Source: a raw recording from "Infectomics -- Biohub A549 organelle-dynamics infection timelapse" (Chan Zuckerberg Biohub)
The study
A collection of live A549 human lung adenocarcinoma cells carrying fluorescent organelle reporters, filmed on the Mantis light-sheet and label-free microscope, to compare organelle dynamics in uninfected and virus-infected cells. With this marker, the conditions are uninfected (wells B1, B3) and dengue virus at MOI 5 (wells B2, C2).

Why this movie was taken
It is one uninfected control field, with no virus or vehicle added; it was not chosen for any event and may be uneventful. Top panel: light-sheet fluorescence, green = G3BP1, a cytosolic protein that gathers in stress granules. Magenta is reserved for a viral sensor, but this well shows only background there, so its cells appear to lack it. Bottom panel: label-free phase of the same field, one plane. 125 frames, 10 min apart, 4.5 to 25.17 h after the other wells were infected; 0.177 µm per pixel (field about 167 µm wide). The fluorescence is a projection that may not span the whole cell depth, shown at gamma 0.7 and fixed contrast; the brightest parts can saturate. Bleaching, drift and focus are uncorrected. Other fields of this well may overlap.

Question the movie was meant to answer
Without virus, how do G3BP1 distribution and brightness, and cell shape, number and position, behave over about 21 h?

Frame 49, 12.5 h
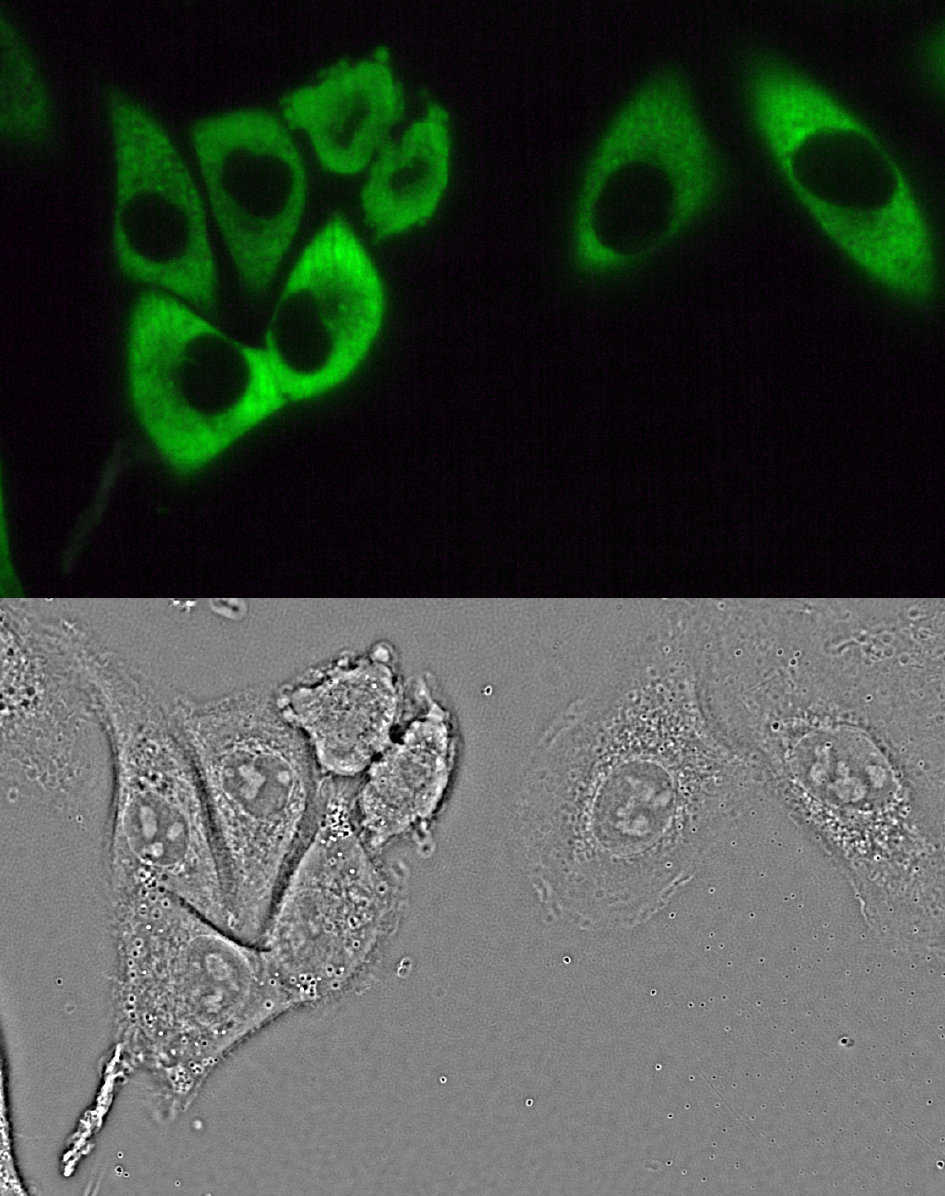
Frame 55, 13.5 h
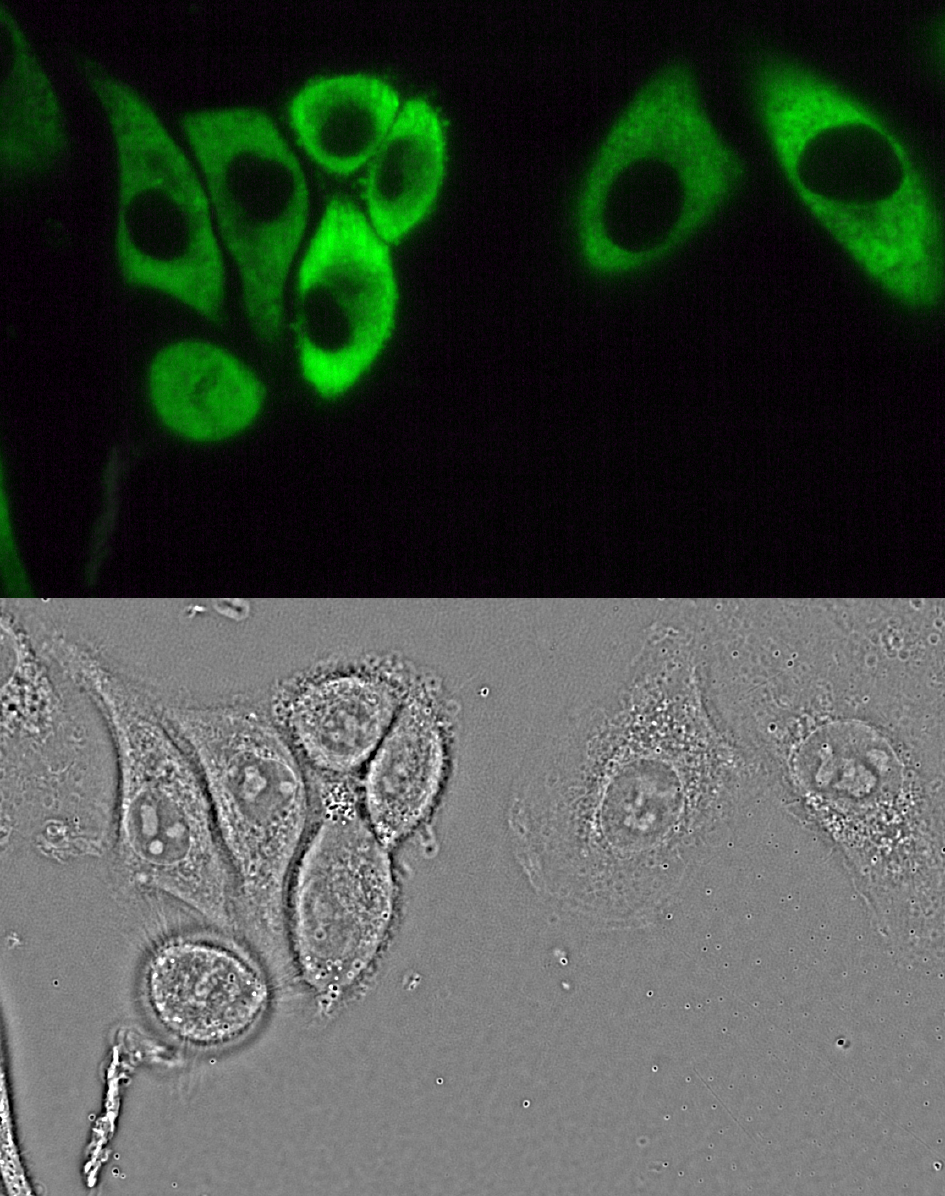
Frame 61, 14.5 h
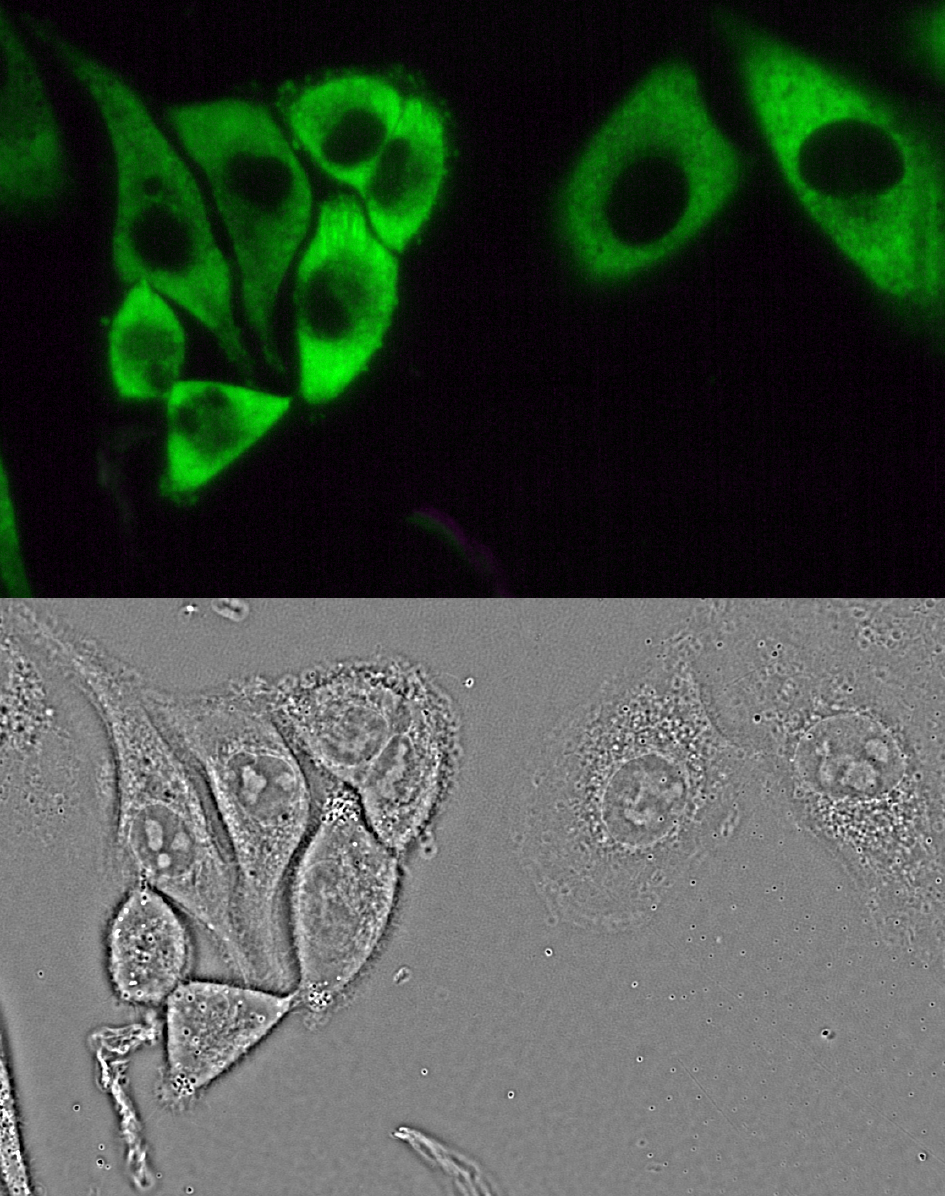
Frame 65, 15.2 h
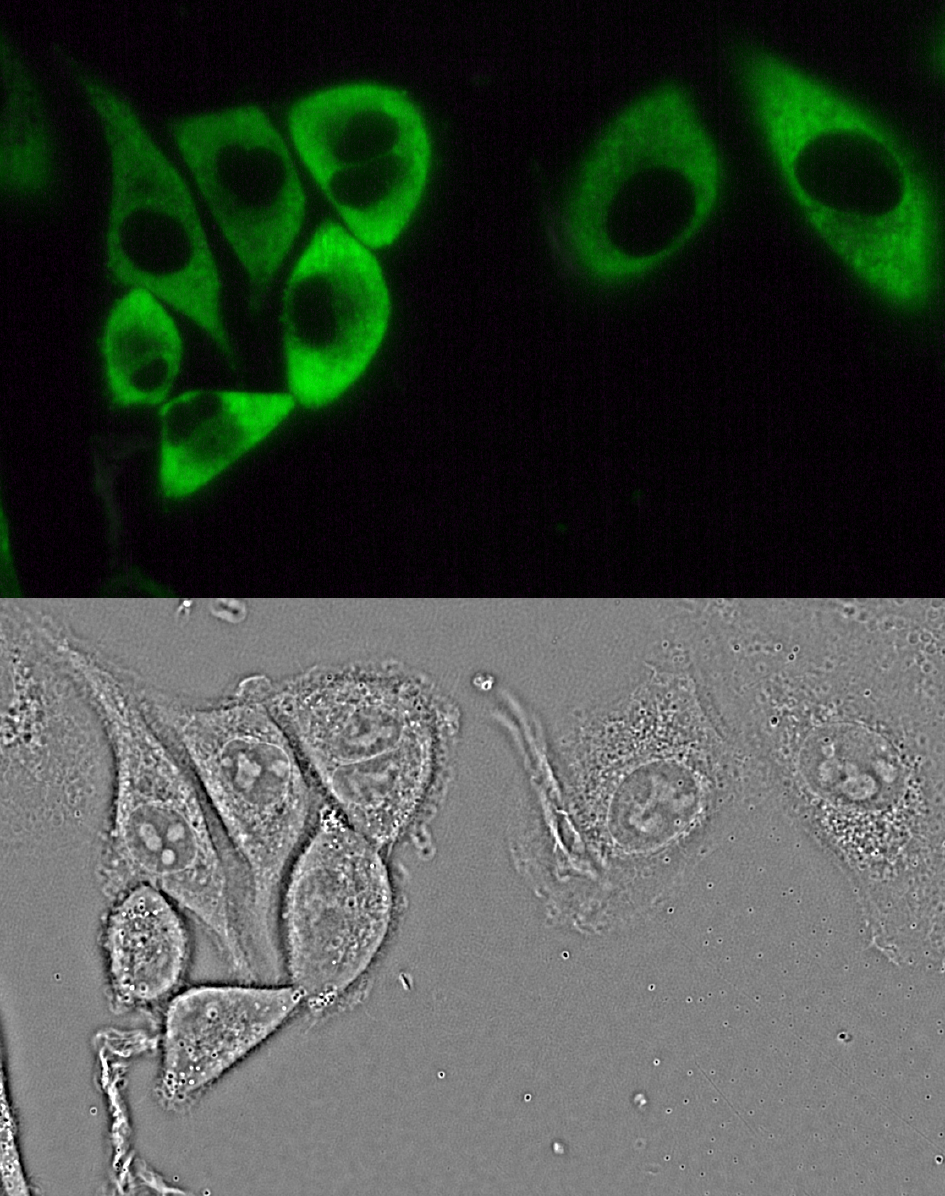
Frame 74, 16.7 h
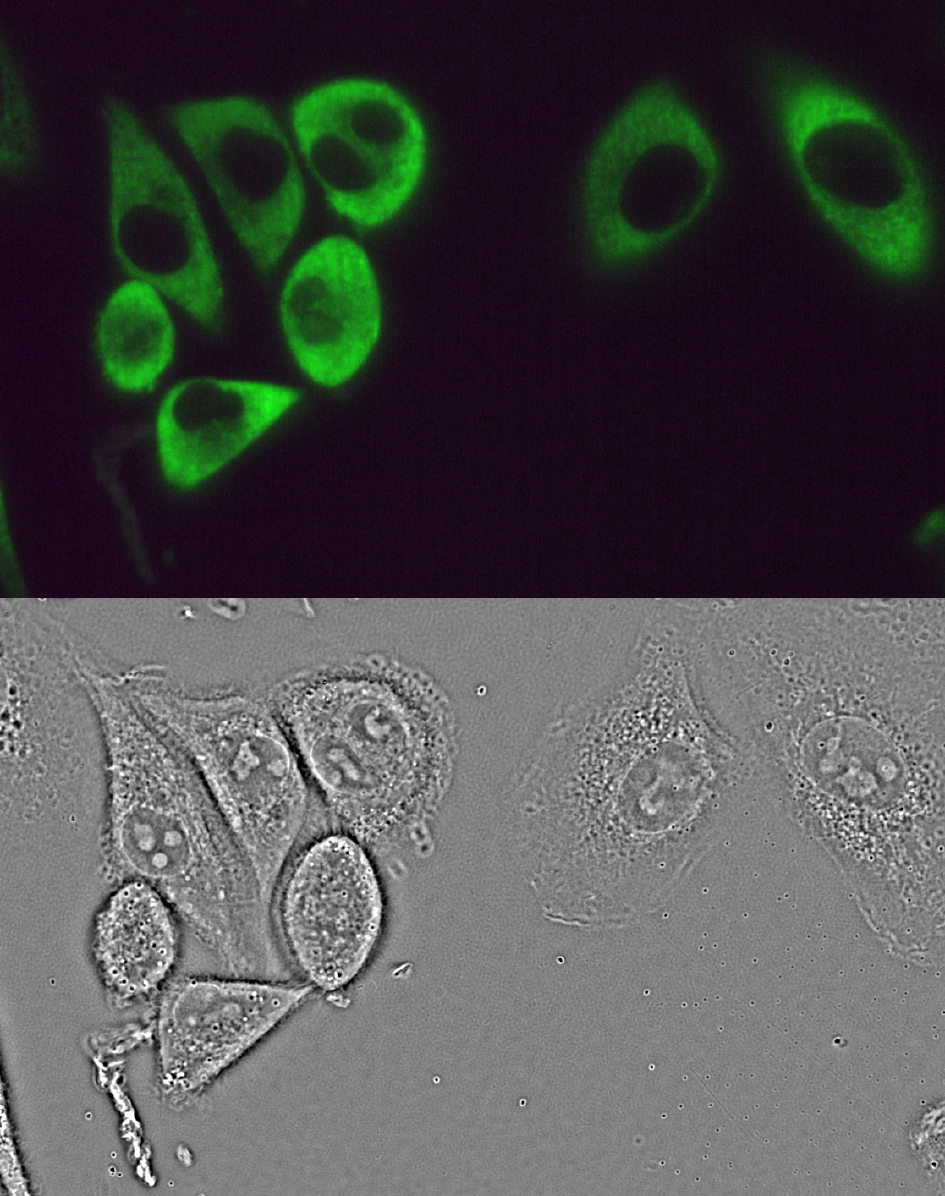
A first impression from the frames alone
A late-regressing cleavage: two re-formed daughters merge into one apparently binucleate cell. The cell furrows deeply at 12.5 h, and the two bodies regain G3BP1-free nuclei and still show a border at 14.5 h. By 15.2 h the outline is one smooth body with nuclei face to face, and by 16.7 h the nuclei have moved apart within continuous G3BP1. Regression 2-3 h after ingression would mean that the bridge was never cut and the cells re-fused through it, a known route to tetraploidy. It happens here without virus or drug, while the two later divisions in the same island stay split. The failed abscission is inferred, because no membrane marker is present.

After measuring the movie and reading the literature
Two new daughter cells apparently merge again
In an untreated dish, one dividing lung cancer cell pinched in two and about two and a quarter hours later the visible boundary between the halves vanished, leaving what looks like one cell with two nuclei, probably a division that failed at its last step, though a hidden border cannot be ruled out.

The decisive tests are missing: there is no membrane, midbody or DNA marker and no z-stack, so neither a continuous cytoplasm nor an uncut bridge can be shown. One control also went against the claim. The bottom pair of the same island looks seamless around two nuclei for about 2.5 h, then shows a faint seam and parts into two whole cells.

What is seen, in one cell, is this. It rounds up, separates its chromosomes and furrows almost through at frame 49 (12.5 h). Two bodies with their own nuclei touch, keep a narrow seam to frame 62 (14.7 h), and from frame 63-64 share one smooth outline with nuclei face to face. The first reader's description holds, with the loss slightly before 15.2 h.

In a band inside the free edge the seam is 35-46% deep at first and 12-21% once the daughters touch. At frames 63-79 the strongest dip wanders but still reaches 12-14% in some frames, overlapping the last true seam values; a noisier interface score is also slightly above its null in several of these frames. After frame 80 it is 10% or less, except where debris intrudes at frame 97. The nuclei close from about 11.5 to 7 um and their axis turns by about 90 degrees in a nearly fixed outline (approximate). After frame 82 one nucleus leaves the imaged depth. The body does not part in the next 10 h. One sister pair in well B3 kept its seam for as long.

Late furrow regression remains the best explanation, about 70%. Two tightly overlapping daughters are the main rival, about 26%: a projection, or a single phase plane, can hide a tilted border. Cause and mechanism are untested.

One of three divisions in this island merged; none was seen in five other movies, sampled coarsely, so no rate follows. Separately, a cell with two nuclei in uninfected well B3 enters mitosis with a single branched chromosome array and splits into three bodies, so at least one binucleate cell existed there without virus.

The record has no paper and does not mention division. The nearest work opened describes untreated human hepatocyte organoids whose furrows regress 0.5-2.5 h after forming in 5-8% of M phases; regression is an accepted route to tetraploidy. What is left is a single unlabelled A549 example of a known event. The raw 3D stack could decide it.

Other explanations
1. Two complete daughters pressed together or overlapping, with an oblique border hidden by the projection: about 26%. For: the bottom pair did look seamless and later parted; weak dips persist at frames 63-79; one nucleus leaves the imaged depth after frame 82. Against: a B3 sister pair kept a visible seam for about 10 h (one pair); no moving border is seen as the nuclei turn; no parting by frame 125.

2. Fusion of two sisters after completed abscission: about 3%. For: the same pictures would result. Against: needs an extra, rarer step (established knowledge); not testable here.

3. Focus loss, spliced frames, saturation or bleaching: about 1%. Against: gradual change, both channels agree, neighbours stay sharp, saturation low.

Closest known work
Nearest: PMC11090133 (opened at passages). Untreated human hepatocyte organoids ingress normally, then regress 0.5-2.5 h after furrowing in 5-8% of M phases, giving binucleate cells. Same: course and delay. Differs: hepatocytes, with membrane and tubulin markers showing lost midbody anchoring. Left as new: only one unlabelled example in an A549 line.

PMC8699595 (opened at passages; review): furrow regression after chromatin bridges gives tetraploid cells. Same outcome; bridges cannot be assessed here.

PMC5438690 (opened at passages): failed cytokinesis gives binucleate cells in tumour spheroids; binucleate cells were also counted in 2D cultures of three other lines. Differs: 3D, attributed to misoriented division.

PMC4910772 (opened at passages): long nanotubes obstruct cytokinesis in MDA-435 cells. Differs: a fibre is the cause.

PMC6721694 (not opened; abstract only): polyploid cancer cells from cytokinesis failure or fusion after heat.

Two A549 searches returned no A549 paper on spontaneous regression; that is a limit of the search, not evidence of absence.

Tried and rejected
The straight-line interface score with automatic nuclear masks failed in crowded frames; it is used for approximate nuclear positions, and its later values that run against merging are reported. A first straightened band caught nuclei and was replaced by a check. Reading the bottom body as a standing binucleate cell was rejected: it parts into two cells, each of which divides. A rate of binucleation was not computed.

